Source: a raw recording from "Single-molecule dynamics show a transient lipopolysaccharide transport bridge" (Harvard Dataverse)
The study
The authors label one subunit at a time (LptA, B, C, D or E) in bacteria, inferred to be live Escherichia coli, and record single molecules by TIRF, which lights only the cell side next to the coverslip. The machine carries LPS from the inner to the outer membrane.

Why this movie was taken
It is one of many recordings, made for tracking, of LptB with LptC(G153R) induced or uninduced. Grey is LptB, the cytoplasmic ATPase of the inner-membrane complex; tag and exact dye are uncertain (the file name says "jf-dye"). Arabinose induces LptC(G153R), a mutant with disrupted LptA binding; the concentration is unknown. No stimulus is given during the movie. Single panel, cell outlines not shown; 150 frames, 0.10 s apart, 0 to 15.2 s, the start of a 51 s recording. The field is a spot-rich 30.7 µm crop, 0.080 µm per pixel, lightly smoothed, static background subtracted, fixed contrast (brightest objects saturate), without bleach or drift correction. Spots can vanish by bleaching, blinking or leaving the lit zone; some may be dye on the glass. Brightness and spot counts are not comparable between movies.

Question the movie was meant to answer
How do labelled LptB spots behave over time, moving or staying in place, when this LptC mutant is induced?

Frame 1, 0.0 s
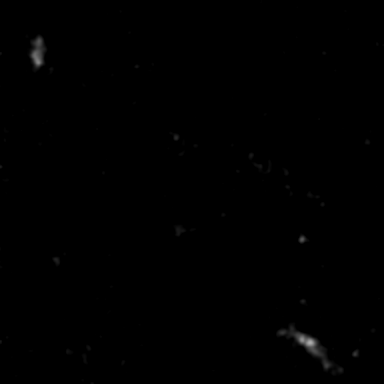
The Lpt machine moves LPS out of the inner membrane, where it is finished, and across the periplasm to the outer surface. In the cytoplasm, a pair of LptB subunits hydrolyses ATP to drive LptFG, which extracts LPS and passes it through LptC to a bridge of LptA and on to LptD and LptE in the outer membrane. From other work, outer-membrane proteins are held in islands, and an inner-membrane complex coupled to them takes on their restricted mobility, while inner-membrane proteins generally diffuse throughout the cell (PMC5852019). An LptB complex joined to a complete bridge should therefore stay nearly in place, while one without a bridge should wander in the inner membrane. LptC(G153R), induced here according to the file name, binds LptA poorly, so complexes that contain it should be less often bridged; the movie tests this by following LptB.

At this moment, LptB signal is concentrated in two elongated, cell-sized patches, about 2.5 and 6 µm long, the longer perhaps more than one cell. These probably hold several overlapping labelled molecules each, or unusually heavy labelling. Elsewhere, separate compact spots, such as the one above the longer patch, could be single LptB complexes or dye on the glass, and a loose string of faint spots may trace other cells. A single frame cannot tell tethered from diffusing LptB.

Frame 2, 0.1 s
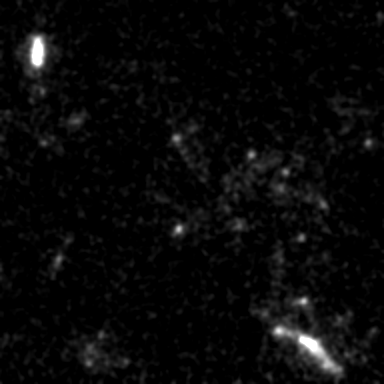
LptB did not become more abundant in 0.1 s. Patches, spots and background all brighten together, as expected if the first frame was only partly illuminated, so the earlier impression that the signal sat mainly in two patches was exaggerated.

With fuller light, many compact LptB spots reappear within about 0.2 µm of their earlier positions, including members of the faint string and the two spots above the longer patch. This makes them real emitters rather than noise, but not yet tethered complexes: a freely diffusing inner-membrane complex would probably move only 0.1 to 0.2 µm in this time, and dye on the glass would also stay put. The spot beside the longer patch is lost despite the brightening, so its molecule probably bleached, blinked or moved away. Diffuse, roughly cell-sized haze between spots could be fast LptB blurred within an exposure, out-of-focus label or cell autofluorescence.

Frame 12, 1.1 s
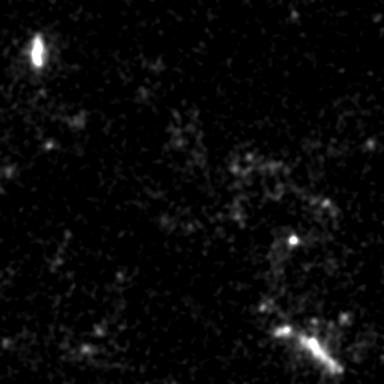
LptB now shows both mobile and nearly stationary behaviour, while the two patches hold position and so rule out appreciable field drift. The clearest mobile candidate lies above the longer patch: it elongates, looks double by 0.6 s, then merges into one brighter compact spot about 0.7 µm from where it began. Two LptB complexes may have wandered into overlap, or one may have slowed or moved closer to the coverslip; overlap does not show binding. Beside the patch, another spot seems to smear to about 1 µm at 0.9 s, but at 1.0 s it is still lit at its own site with a second spot 1.3 µm away. A neighbour that lights for about two frames, not a fast step, therefore explains the smear.

By contrast, an emitter in the faint string reappears within about 0.3 µm throughout. This could be bridge-tethered LptB, but a second is too short to prove it: a slow inner-membrane complex could stay as close, and the inner-membrane protein TonB is confined to a radius of about 0.27 µm in its own membrane (PMC5147803). Dye on glass would look the same. The bright spot left of the string fades by 0.6 s, from bleaching, blinking or departure. Nothing here yet ties mobility to LptC(G153R).

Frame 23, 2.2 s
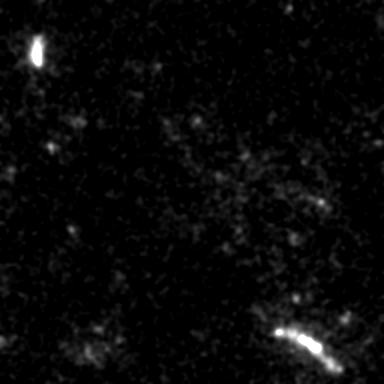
Some LptB now stays confined while other LptB redistributes within an apparently fixed envelope. The bright spot above the longer patch keeps its place until 1.3 s, then resolves into a close pair about 0.6 µm apart at 1.5 to 1.6 s, dimmer in total by about a third. By 1.7 s the LptB signal is one bright compact spot again, as bright overall as before; it fluctuates, is bright once more at 2.1 s, and drops within one frame to a faint remnant at 2.2 s. The pair supports the earlier overlap of two LptB emitters, and the return of full brightness means the dimming was temporary, from blinking or a change in depth, rather than bleaching. The two stay within less than about 1 µm of each other, so both seem confined to one small membrane region, perhaps by bridges, perhaps by other trapping.

In the longer patch, LptB signal fills the earlier gap and its bright foci shift while the outline holds, consistent with several complexes moving in the inner membrane, though overlapping blinking could mimic this. The spot beside it stays within about 0.3 µm, a tethered candidate or dye on glass. The spot at its upper end disappears after 1.4 s, by bleaching, blinking or moving away. None of this identifies the mutant's effect.

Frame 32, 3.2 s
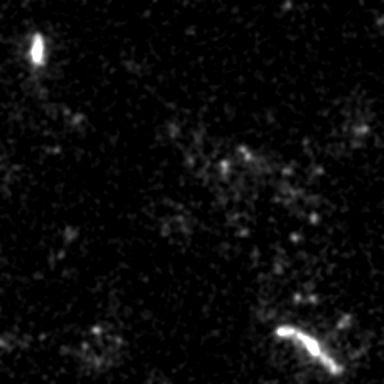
Several LptB molecules behave as confined, while others turn on at new sites nearby. The clearest confined one, between the faint string and the longer patch, vanishes around 2.6 s, returns by 2.7 s within about 0.2 µm, and stays through 3.2 s. A dark interval with return to the same place suggests blinking rather than loss. Another faint emitter to its left shifts only 0.3 to 0.4 µm over the interval. Both fit LptB held by a bridge, though dye on glass fits the fixed one equally well.

The spot just above the longer patch fades by 2.4 s as another appears about 1.2 µm away. That could pass for a jump, but both sites are lit together by 2.8 s and again at 3.0 and 3.2 s, so at least two emitters are present, and intermittent visibility can mimic travel. The emitter at the string's right end likewise fades by 2.9 s while a spot about 1.3 µm away brightens to 3.2 s; that second site was already faintly lit at 2.5 s beside the first, so it is different LptB. Persistent sites despite induction of LptC(G153R) cannot yet be attributed to intact bridges.

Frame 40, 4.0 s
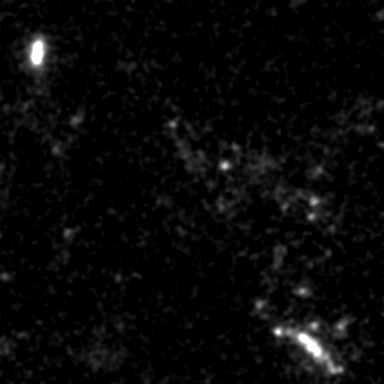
LptB molecules that stay put are now dropping out one at a time, which separates how long a site lasts from how long its dye stays lit. The confined LptB between the faint string and the longer patch holds within about 0.3 µm while bright to 3.6 s, dims in place and is gone by 4.0 s. Bleaching or another dark interval fits better than escape, since a released complex should have wandered first. In the string, another emitter shows a one-frame displacement of about 0.5 µm at 3.4 s, then stays within about 0.2 µm from 3.5 s and is brightest at 3.8 to 4.0 s, so it becomes a tethered candidate, or dye on glass.

Above the longer patch, one of the two separate LptB spots is lost at 3.3 s while the other lingers to 3.6 s. The lost site lights again at 3.8 s within about 0.2 µm and then shifts about 0.5 µm by 3.9 s, as mobile LptB would after a dark interval, though another molecule could have replaced it. The patch's upper arm thins while its end focus stays, probably through bleaching or rearrangement of overlapping molecules. LptC(G153R)'s effect remains untested.

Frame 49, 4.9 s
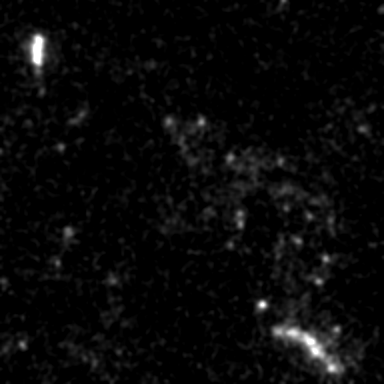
LptB in this region divides into sites that keep their place and molecules that do not. A pair of LptB emitters about 1.2 µm apart in the string each stays within about 0.3 µm until 4.8 s; by 4.9 s one is gone and the other has faded. Beside the longer patch, LptB dims at 4.1 s, then brightens from 4.3 s at the same site and is strong from 4.5 s. Varying depth in the evanescent field, blinking or a second dye could explain this, without showing activity or assembly. Both behaviours fit bridge-tethered LptB or dye on glass.

The string's earlier tethered candidate holds until 4.3 s, then dims and shifts about 0.6 µm by 4.6 s without a fully dark frame, and stays near the new place to 4.9 s. That could be LptB let go and held again, or a second molecule lighting as the first fades. Nearby, two emitters approach from about 1.4 to 0.9 µm between 4.6 and 4.9 s, suggesting mobile LptB.

The longer patch's upper arm refills, so its earlier thinning was probably redistribution or blinking rather than permanent bleaching. LptC(G153R)'s contribution remains unresolved.

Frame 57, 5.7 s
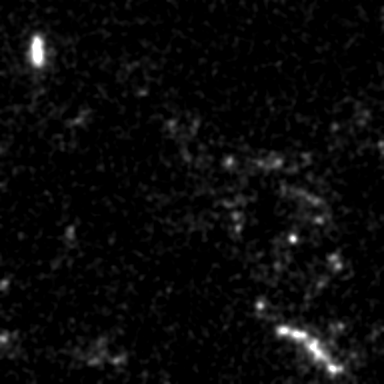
LptB confinement is clearest now in a few emitters that stay put through most of the interval. One between the string and the longer patch drifts about 0.4 µm by 5.3 s, then stays within about 0.2 µm and is brightest at 5.7 s, suggesting mobile LptB settling, perhaps by capture on a bridge, though one short slowdown could be chance. Another in the string holds within about 0.3 µm throughout. LptB beside the longer patch also keeps its site, but dims, recovers at 5.4 s, dims and recovers again, so its changing light probably reflects blinking or depth rather than arrivals and departures.

To the right, one LptB emitter keeps its place to 5.3 s while a second site, about 1.1 µm away, is already faintly lit at 5.0 to 5.2 s. The first then creeps about 0.5 µm and the second brightens, so the close double spot at 5.7 s is two LptB molecules, not one that jumped. A close pair nearer the string disappears and returns near its old sites, consistent with blinking or replacement. Confinement still cannot distinguish bridges from dye on glass or show the mutant's effect.

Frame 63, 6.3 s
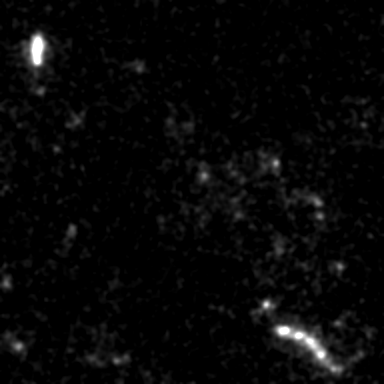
LptB beside the longer patch, earlier a tethered candidate, now looks less firmly fixed: it creeps about 0.5 µm toward the string of spots' right side over 0.6 s while the patch's outline stays put. Field drift cannot explain this, and dye stuck to the glass becomes less likely. Slow inner-membrane diffusion or a flexible attachment fits, although two overlapping emitters could mimic it.

The LptB that seemed to settle between string and patch shifts about 0.4 µm, fades over two frames and is gone by 6.0 s. Its pause was brief, so capture on a bridge is not established; bleaching, blinking or departure could end it.

To its right, the two LptB sites, about 0.8 µm apart, stay lit together until 6.1 s, and only one clearly remains by 6.3 s. The survivor keeps its place within about 0.2 µm, so the loss of its neighbour was the loss of one dye's light and not a merger. One string emitter holds within 0.3 µm. The patch's end focus fades and returns, continuing its redistribution or blinking. LptC(G153R)'s effect remains untested.

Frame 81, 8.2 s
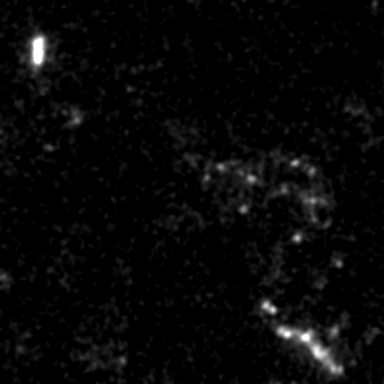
LptB at the right edge of the region remains confined for 1.9 s: one emitter stays within about 0.4 µm throughout, dimming for single frames without moving. That suits a bridge-tethered complex, or dye on the glass. A second emitter, at the string's right end, moves only about 0.6 µm until 7.5 s. By 7.7 s a spot is lit about 1.2 µm away while the first still shines, and at 8.0 s a third, roughly 2.5 µm beyond, glows faintly with both still lit; by 8.2 s that third spot is bright. These are therefore different LptB molecules lighting up, not one being released.

Beside the longer patch, LptB is already elongated by 6.9 s and resolves by 8.2 s into a pair 0.6 to 0.7 µm apart, with one member briefly dominating at 7.8 s. The earlier apparent creep is therefore weaker evidence of movement, as alternating brightness of two neighbours could produce it.

Several compact LptB spots are lit in the string at 8.2 s, while the longer patch's foci shift inside an unchanged outline. Blinking and short-range movement both fit; LptC(G153R)'s effect stays unresolved.

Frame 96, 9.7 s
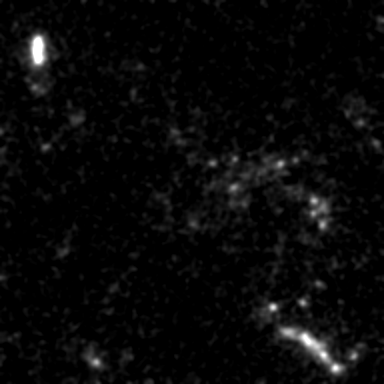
Several LptB molecules now stay confined until their light is lost, so blinking and bleaching, rather than escape, probably end many of these visible episodes. One emitter below the string holds within about 0.3 µm from 8.2 to 9.4 s, dims over the last frames and is gone by 9.7 s. Another, above the longer patch, is lost at 9.4 s but is lit again at 9.7 s within about 0.2 µm of its earlier site, as a blinking, confined LptB would be.

The pair beside the patch widens from about 0.6 to 1.2 µm by 9.0 s; by 9.4 s only the member nearer the patch clearly remains. Their growing separation supports two LptB with some independent, short-range movement. At the string's right end, one site persists from 8.4 s and is resolved by 9.7 s as part of a group of close emitters, probably several complexes in one cell.

Confinement could still mean bridges or, for the most fixed spots, dye on glass, so LptC(G153R)'s effect remains unresolved.

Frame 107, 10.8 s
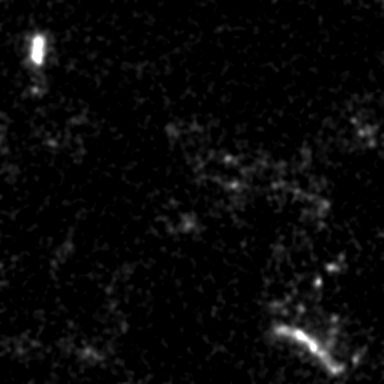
Three LptB sites above the longer patch now hold their places together while their light comes and goes, so blinking or shallow depth changes, rather than travel, account for most of what happens there. The emitter nearest the patch's upper end goes dark from about 10.1 to 10.2 s, relights by 10.4 s within about 0.1 µm of its old site, then fades by 10.8 s. With the farthest site, which also came back in place at 9.7 s, two neighbouring sites have now gone dark and returned. One confined molecule blinking explains each case more simply than a chance replacement, though so precise a return also suits dye on the glass. The farthest of the three stays within about 0.35 µm and brightens, while the middle one shifts about 0.5 µm and dims, so it may be less firmly held. Two new emitters light at 10.5 s, about 1.9 and 2.9 µm beyond the farthest. Because that neighbour stays lit, these are other LptB molecules rather than a jump.

The group at the string's right end loses its members' light by 10.8 s; its lowest member remained within 0.3 µm until it faded. Persistent confinement is seen, but neither bridge attachment nor an effect of LptC(G153R) is shown.

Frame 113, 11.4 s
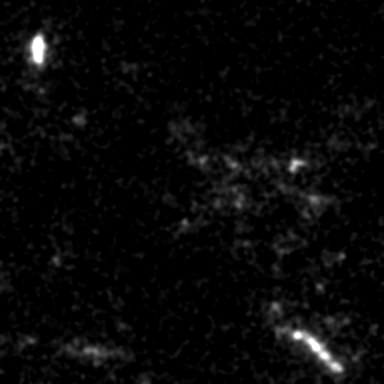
LptB above the longer patch stays confined across a whole row of sites. Three emitters, spaced about 1.6 and 1.1 µm apart, mostly keep their relative positions while each flickers. The one nearest the patch creeps about 0.4 µm by 11.4 s, when the middle one is lost. The row could mark several complexes along one cell's envelope, though its cell outline is unseen. Beside the patch's upper end, the site that faded by 10.8 s lights again, peaks at 11.0 s and persists within about 0.3 µm. This further return favours one blinking LptB, or dye on the glass, over repeated chance arrivals.

In the right part of the string, LptB lights strongly from 11.1 s, within about 0.5 µm of where an emitter was last seen at 10.6 s, is brightest at 11.2 to 11.3 s without shifting more than about 0.2 µm, then dims and smears by 11.4 s. The same molecule may have left a dark state or moved closer to the coverslip, or a neighbour in the same place may have lit. The smear suggests movement or a second emitter, but one frame cannot show release from a bridge. LptC(G153R)'s effect remains unresolved.

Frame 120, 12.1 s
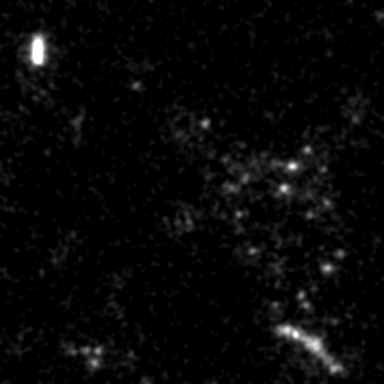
LptB now resolves into many compact, short-range-confined emitters. Spots sharpen from 11.8 s in the string, above the longer patch and in a separate cell-length haze, which breaks into several foci. A small focus change is likelier than widely separated LptB complexes all slowing or arriving at once, so this is no evidence of new bridges.

The string emitter that smeared at 11.4 s stays within about 0.3 µm and is compact again, weakening the idea that it moved off. Below it, another LptB is visible from 11.6 s, shifts about 0.6 µm and is brightest at 12.1 s. Above the patch, the farthest member of the row holds within about 0.2 µm throughout, while a spot near the lost middle site relights by 11.8 s and brightens in place, probably the same LptB after a dark interval.

LptB in the longer patch spreads toward its upper end as its brightest foci weaken, by short-range movement or blinking. LptC(G153R)'s effect remains unresolved.

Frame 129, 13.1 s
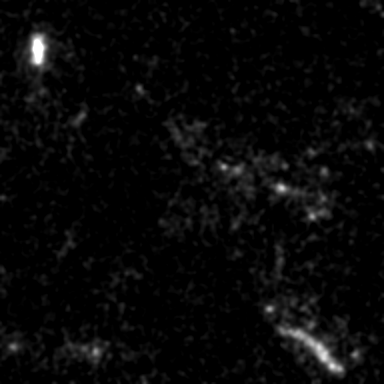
LptB in the right part of the string holds its sites while light passes between neighbours. The lower emitter, which probably shifted before 12.1 s, now stays within about 0.3 µm for the full second despite dimming at 12.8 s. That again suits capture on a bridge after wandering, or simple confinement; dye on glass fits only if the earlier shift was a second molecule. To its right, two LptB sites 1.6 µm apart brighten together at 12.2 s, then the lower dominates from 12.8 s as a third emitter resolves beside it. Fixed sites with exchanging brightness suggest blinking or depth changes, not one complex hopping.

Above them, an LptB spot elongates, resolves into two about 0.8 µm apart by 12.4 s and fades, so two emitters had probably overlapped.

Near the patch, one LptB stays within 0.3 µm until it fades at 12.9 s; a spot 2.7 µm away at 13.1 s, near a site lit earlier, is probably different LptB. LptC(G153R)'s effect remains unresolved.

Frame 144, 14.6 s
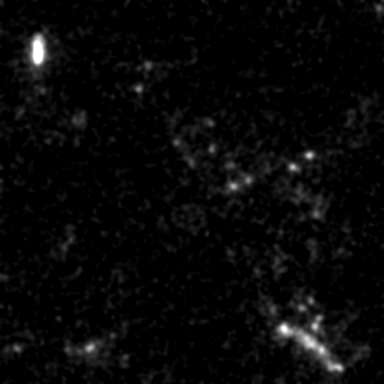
LptB in the right part of the string shows one of the longer confinements so far. The lower emitter, held since 12.1 s, stays within about 0.3 µm until 14.3 s, when it is still bright, and is gone by 14.6 s. A complex diffusing freely in the inner membrane would probably have left that area within two seconds, unless it moves slowly; but membrane domains can also confine a protein, as they do TonB, to about 0.27 µm in radius (PMC5147803), so a bridge is not the only way to hold it. The spot lit 1.9 µm away at 14.6 s is no escape, because light appeared within about 0.4 µm of that site at 13.3 and 14.1 s while the confined LptB was also lit.

Above and beside the longer patch, five LptB sites are visible at 13.3 s, and most can be followed to 13.9 s with shifts of about 0.3 µm or less. Several dim and return near their old places by 14.6 s, suggesting confined complexes in a neighbouring cell, or dye on glass. Within the patch, the lower focus weakens as the upper end brightens, by blinking or short-range movement. LptC(G153R)'s effect remains unresolved.

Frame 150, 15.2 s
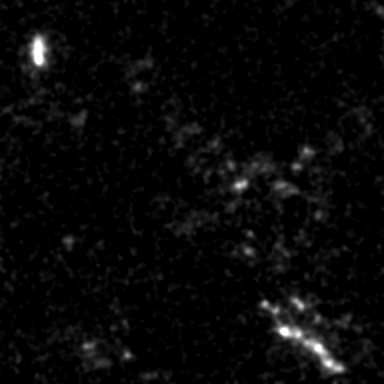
LptB near the longer patch remains confined at several neighbouring sites while partners light up beside them. Above the patch's upper end, one emitter stays within about 0.3 µm throughout and a second lights about 1.2 µm away by 14.9 s, then also holds. Since both are lit together, this is another LptB, not a hop. To their right, one site keeps its place while a neighbour shows 0.9 µm to one side at 14.6 s and, after that light is lost, another shows 0.7 µm to the other side at 14.9 and 15.2 s. The first neighbour had held its own site since 13.7 s, so two LptB molecules are likelier than one that suddenly moved.

In the string, a pair 1.3 µm apart gives way to one elongated spot between them, suggesting short-range movement or changing visibility.

Across these 15 s, LptB shows repeated confinement alongside possible wandering. Confined LptB could be bridge-bound or trapped in another way. Nearly all spots fall on the rod-shaped haze of cells, so dye on the glass can explain few of them. Whether LptC(G153R) leaves LptB unbridged needs many tracks, compared with and without induction.

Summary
In the cytoplasm, LptB hydrolyses ATP to power LptFG, which lifts LPS from the inner membrane through LptC onto an LptA bridge to LptD and LptE. From other work, coupling to outer-membrane proteins restricts an inner-membrane complex (PMC5852019), so bridged LptB should be nearly immobile and unbridged LptB should diffuse. Confinement alone is not proof, since TonB stays within about 0.27 µm in its own membrane (PMC5147803).

LptB showed both confined and apparently mobile behaviour throughout. Near 1.1 s one emitter had shifted about 0.7 µm, then split into a pair at 1.5 s and became one spot again at 1.7 s. Long confinements include a spot beside the longer patch (0.8 to 3.1 s), one at the right edge (5.5 to 9.3 s, dim for a frame) and one in the string (12.1 to 14.3 s). Most spots lie on rod-shaped haze, so the "string" is a clump of cells. The longer patch kept its outline while its foci changed and its light fell by about a quarter to a third, probably by bleaching. Several apparent jumps proved to be separate emitters once both were lit, as at 2.8 and 8.0 s. No lasting change in mobility was evident.

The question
The movie answers this partly: LptB spots both stay and probably move, but the effect of LptC(G153R) is not answered. Confinement is best supported by the long episodes above. Movement is suggested at 0.1 to 1.1 s, at 4.3 to 4.6 s and by the separating pair at 8.2 to 9.0 s, though blinking neighbours could mimic it. The mutant was induced according to the file name, and confinement was not abolished; confined spots could be remaining bridges or other trapping, and a few could be dye on glass. Two uninduced recordings also show both behaviours. Rough tracking gave a mean squared displacement over 0.3 s of about 0.11 to 0.12 µm² there, against 0.07 to 0.09 µm² in three induced fields, so LptB did not look freer on induction. So few fields, with different crowding and contrast, cannot settle it. Many tracks with and without arabinose, plus wild-type LptC and label-only controls, are needed.

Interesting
1. Some places light up again and again. Between the string and the longer patch, LptB was lit within about 0.45 µm in four main episodes (0.1 to 2.4, 2.7 to 3.9, 4.9 to 5.9 and 8.2 to 9.6 s), and a site beside the longer patch's upper end went dark and relit at 10.4 and 11.0 s. This could be blinking, confined LptB, or a preferred docking site visited by different molecules. I moderately favour blinking for the short gaps; the long gaps leave both open. Dye blinking in fixed cells, then two-colour imaging with LptD, would test this.

2. One LptB shifted about 0.6 µm by 12.1 s, then stayed put until 14.3 s. This could be capture on a bridge, but confidence is low because the shift may involve two molecules. Sparser labelling and LptA depletion should show whether wander-then-stop tracks depend on bridges.

3. Haze fills rod-shaped outlines between spots, including a cell-length streak near the field's lower edge at 11.4 s, with distinct foci there by 12.1 s. It could include fast LptB free of LptFG, or be out-of-focus label or autofluorescence. Confidence is low. Millisecond stroboscopic exposures, an unlabelled strain and an LptB mutant unable to bind LptFG would distinguish these.

